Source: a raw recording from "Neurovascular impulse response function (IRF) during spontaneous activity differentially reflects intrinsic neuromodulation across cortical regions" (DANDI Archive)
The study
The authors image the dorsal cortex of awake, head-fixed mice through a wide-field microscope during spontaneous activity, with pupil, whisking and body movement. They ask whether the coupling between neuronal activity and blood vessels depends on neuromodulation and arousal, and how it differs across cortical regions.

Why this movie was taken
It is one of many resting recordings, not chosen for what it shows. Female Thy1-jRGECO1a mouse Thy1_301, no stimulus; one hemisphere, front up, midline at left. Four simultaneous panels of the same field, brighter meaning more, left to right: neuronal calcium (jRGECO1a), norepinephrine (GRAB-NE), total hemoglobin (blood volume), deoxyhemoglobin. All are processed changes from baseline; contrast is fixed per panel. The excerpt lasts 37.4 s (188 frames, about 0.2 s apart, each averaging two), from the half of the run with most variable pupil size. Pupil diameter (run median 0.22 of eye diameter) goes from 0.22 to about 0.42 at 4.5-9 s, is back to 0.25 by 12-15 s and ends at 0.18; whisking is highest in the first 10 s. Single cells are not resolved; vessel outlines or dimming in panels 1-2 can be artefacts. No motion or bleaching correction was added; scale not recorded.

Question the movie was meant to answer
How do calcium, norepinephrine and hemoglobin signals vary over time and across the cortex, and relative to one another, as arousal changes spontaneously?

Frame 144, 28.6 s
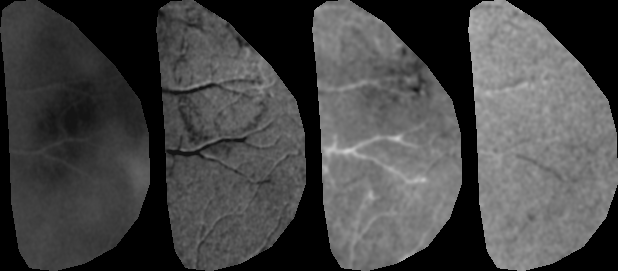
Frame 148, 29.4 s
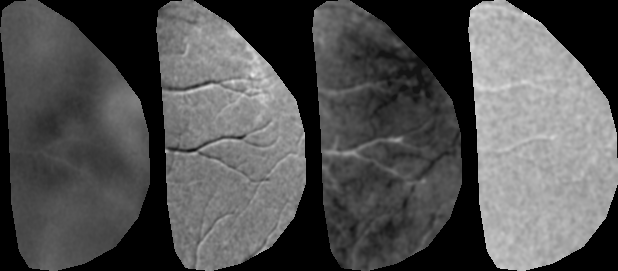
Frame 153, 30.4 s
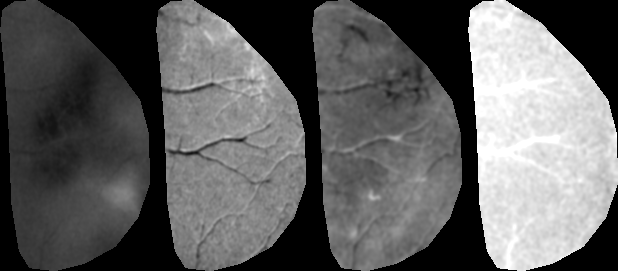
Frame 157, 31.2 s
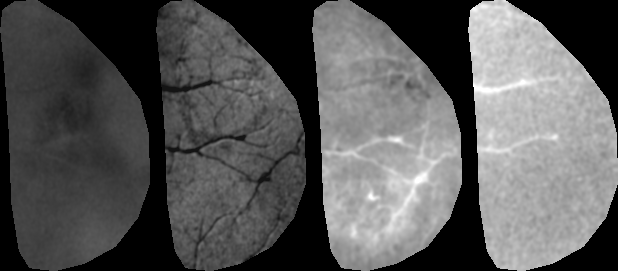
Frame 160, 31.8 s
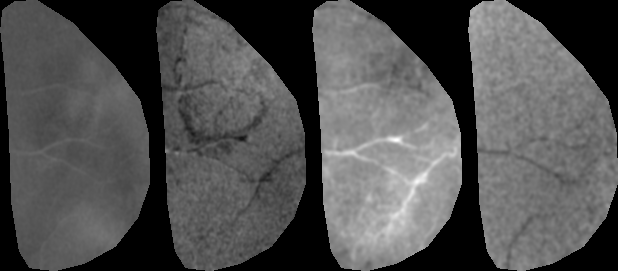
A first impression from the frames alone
Blood appears to collect at one venous junction and stays there through later vascular cycles. Seen: at 26.6 s a compact spot at the fork stands out while the vein is faint. It remains in sampled frames to 37.4 s, including the low-volume frames 33.4 and 36.2 s, and becomes clearer than the trunk. It was not a separate spot in the 22.4 s trough. GRAB-NE has a dark spot there from about 30.8 s, most isolated at 33.0-33.4 s. The notes treat the vein as one unit. Inference: local distension, slow flow or red-cell accumulation at a confluence, or a deeper vein entering there. A small leak or an optical change such as surface debris or bubble would look similar.

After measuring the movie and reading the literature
Blood signal builds up at one vein junction
In one clip of one resting mouse, a short piece of a brain-surface vein where two branches join gained extra blood signal over about ten seconds and kept it for the last six seconds, while the vein around it did not; the cause is not known.

This is one event at one vein junction in one movie, not seen in five others. The checks that would settle its cause could not be run: the full 10-minute recording, the raw reflectance images, and flow at the fork.

Pial veins carry blood from the cortex to the midline sinus and fill and empty with each slow vascular cycle. One short segment stopped emptying. It lies where two tributaries meet on the posterior midline-draining vein. Its total-hemoglobin contrast rose across three of four volume waves (trough values 0.55, 1.26, 1.79, 2.62, then 2.57 uM), while five other vessel points changed by 0.18 uM or less. No other of 26,487 pixels changed more. The reader's observation is confirmed, with two corrections: the rise starts at about 23 s, not 26.6 s, and deoxyhemoglobin rises too.

The dark spot in the norepinephrine panel needs no norepinephrine change: its slope against hemoglobin is that of other vessel pixels. The group's methods correct the green channel using fixed path lengths, which can leave such vessel residue (inference).

Is it blood? About a third of the added signal is deoxyhemoglobin (interval 8-49%). A colourless obstruction should appear mostly as deoxyhemoglobin, by approximate constants. The spot fills the vessel's Y and stays inside it.

Several results go against a stronger reading. Vessel width did not change. The vein just downstream follows the volume waves as closely as the spot, so the timing is ordinary; only the retention is unusual. The raised deoxyhemoglobin slope is matched by 24 of 662 vessel pixels. Calcium does not darken, but it does not at other vessels either. A plug is less likely, since tributaries do not engorge and the sibling branch shares the downstream fall. Distension, slow red-cell packing and a deeper vein joining here remain open.

Could processing make it? Averaging two frames and smoothing by 1.5 pixels blur size but cannot create a lasting step at one site. The baseline is the run average, so the amount is relative. Linear detrending applies to fluorescence and cannot make steps. Display clipping touched few frames, excluded from the composition test. Movement is present but does not track the spot. The excerpt hides whether it occurred earlier or ended later, and the same fork was not identified in the mouse's other run.

The nearest paper opened reports infected red cells collecting at sinus confluences in malaria. What is left as new is retention over seconds at one pial junction in a resting mouse.

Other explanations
1. A deeper ascending vein opening at the fork. For: compact site. Against: the signal follows the trunk and Y shape for 11 px with no tissue patch around it. About 12%; could combine with the main reading. Not testable without depth.

2. Partial plug or thrombus. For: persistence, sharp upstream edge, lower contrast downstream. Against: tributaries do not engorge, and the sibling branch falls equally. About 8%.

3. Surface debris, bubble or mobile overlying material. For: one spot in one movie; calcium unchanged. Against: growth inside the vessel outline and hemoglobin-like composition (approximate constants). The calcium test does not decide, because other vessels do not darken there either (slope -0.03). About 8%.

4. Motion or focus. For: movement is present. Against: little correlation, one-signed, other vessels do not change together. About 5%.

5. Leak outside the vessel. Against: no spread beyond the outline. About 2%.

6. A real norepinephrine drop. Not needed: the slope matches other vessels.

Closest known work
Nearest opened: PMC10944460. Infected red cells accumulate at the T-shaped confluences of dural sinuses, with reduced venous flow, in mice with malaria. Same: accumulation at venous junctions. Differs: disease, days, SPECT, large sinuses. Left as new: a gain over seconds at one pial vein junction in a mouse not described as diseased.

PMC11931294 (opened): HbT falls early in large midline draining veins with locomotion in awake mice. Same vein class; whole-vein response, no junction-local retention in the passages read.

PMC13351919 (opened): red cells linger at the apex of small-vessel bifurcations in vivo. Same: slowing at junctions. Differs: single cells, diverging forks, brief.

PMC11177117 (opened): same instrument and processing; no such event in the passages read.

PMC5355999 (search result only, not opened): red-cell aggregates in a T-shaped bifurcation in vitro.

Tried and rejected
- Steps driven specifically by volume waves: spot growth follows tissue volume (derivative correlation 0.55; 0 of 39 circular shifts as high), but the same vein just downstream follows it as well or better (0.61, 0.66). Tracking is therefore ordinary; only the lack of release is unusual. The fourth wave added nothing.
- Cross-movie detector 1 missed the known spot, so its nulls were discarded and it was rebuilt.
- Outflow obstruction from the downstream fall: the sibling branch falls too.
- Larger deoxyhemoglobin swings at the spot late on: not reliable (gain 0.37, 0.53, 0.26).
- Lateral widening: none.
- Deoxygenation slope as proof of slow flow: 24 of 662 vessel pixels match it.
- Calcium channel as a test of debris: not informative.
- Look-alikes in rec_16124003: whole-vessel swings that reverse.

